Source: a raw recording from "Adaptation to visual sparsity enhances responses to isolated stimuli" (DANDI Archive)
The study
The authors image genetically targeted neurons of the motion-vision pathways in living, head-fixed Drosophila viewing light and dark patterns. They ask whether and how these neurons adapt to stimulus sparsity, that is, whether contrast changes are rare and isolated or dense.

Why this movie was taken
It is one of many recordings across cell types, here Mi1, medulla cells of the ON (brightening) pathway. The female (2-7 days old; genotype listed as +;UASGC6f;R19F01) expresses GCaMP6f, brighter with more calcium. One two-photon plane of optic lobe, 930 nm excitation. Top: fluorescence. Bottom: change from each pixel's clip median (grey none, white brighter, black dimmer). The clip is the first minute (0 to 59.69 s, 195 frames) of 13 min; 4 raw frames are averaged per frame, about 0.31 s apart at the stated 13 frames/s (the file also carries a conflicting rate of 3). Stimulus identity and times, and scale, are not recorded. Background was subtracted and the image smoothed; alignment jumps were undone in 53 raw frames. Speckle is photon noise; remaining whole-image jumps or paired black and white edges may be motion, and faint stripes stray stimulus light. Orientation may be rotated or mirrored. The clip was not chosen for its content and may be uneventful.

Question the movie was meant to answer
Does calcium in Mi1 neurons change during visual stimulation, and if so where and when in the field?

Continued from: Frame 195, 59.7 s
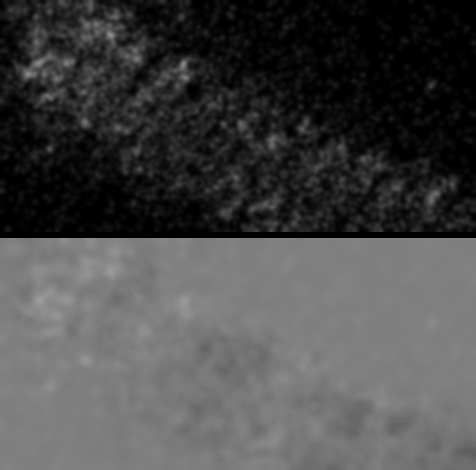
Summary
Each Mi1 neuron serves one medulla column, so neighbouring cells map neighbouring points of the visual scene. From other work, brightening reduces inhibitory glutamate from L1, so Mi1 depolarises, calcium enters and the cell drives T4. GCaMP6f reports that calcium.

In the first 4 s calcium rose once and drained unevenly, without a sign of brightening. From 4.3 to about 17.5 s it rose and fell across the whole array seven times, every 2.0 s. Speckle outside the neuropil, probably stray screen light, stepped up with each rise and led it, so these were probably flashes about 1 s long. The rhythm then stopped, and calcium sank to about a quarter of its median near 19 s. From 20.6 s columns were recruited in order. A fast wave crossed the map at 27.7 to 29.2 s, and two others ran the opposite way at 38.0 to 39.3 s and near 48 s. A last surge near 55.5 s faded in the original direction. Slow, weak sweeps, brief pulses at 30.5 and 40.9 s and sustained lows lay between. At 59.7 s only the starting end and an arbor beside it had recovered.

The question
Largely yes. Mi1 calcium changes strongly, mainly in the labelled neuropil. Between 4.3 and 17.5 s it follows the apparent screen steps. In other flies of the dataset the same seven steps recur, with L1 and Tm1 calcium in the opposite phase. Later changes are local. At 10.8 s most arbors are far above their medians, at 26.8 s they are moderate, at 45.2 s the exit end is low, and at 59.7 s mainly the starting end is raised. The waves at 28 and 39 s are the best evidence for ordered local change, because peak time shifts steadily from column to column, which focus drift would hardly produce. A Tm1 recording with the same flash schedule shows transients near 27.7, 38.8, 46.8 and 55.7 s, so these waves probably share a moving stimulus. Tissue displacement makes several amplitudes unreliable. Stimulus identity is inferred, and adaptation to sparsity cannot be tested.

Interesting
Mi1 calcium began to fall before the screen darkened in several flashes, most clearly at 4.9 s, when two-thirds of the rise had gone under undiminished speckle. This fits the transient-plus-plateau response of Mi1 to light [PMC13211874]. I am fairly sure of the order, less so of its size at 0.31 s sampling. Longer flashes, a photodiode and faster imaging would measure it.

Waves crossed the same columns in both directions at similar speed, about 1.3 s for most of the map near 28 and 39 s. Mi1 would then supply T4 with ordered input whichever way the pattern moves, leaving direction to be computed downstream. I am confident of the two opposite orders, and less sure of the cause. Known edges in both directions would test it.

The edge row of arbors seemed to sink deepest in lows, but it is mostly the best-labelled part: the deepest-dimming spots had nearly twice the baseline of the rest, and their fractional fall was only slightly larger (to about 0.36 against 0.41 of the median). More indicator or more tissue in focus is therefore likelier than stronger inhibition. A calcium-insensitive red label and a z-stack would settle this and identify the layer.

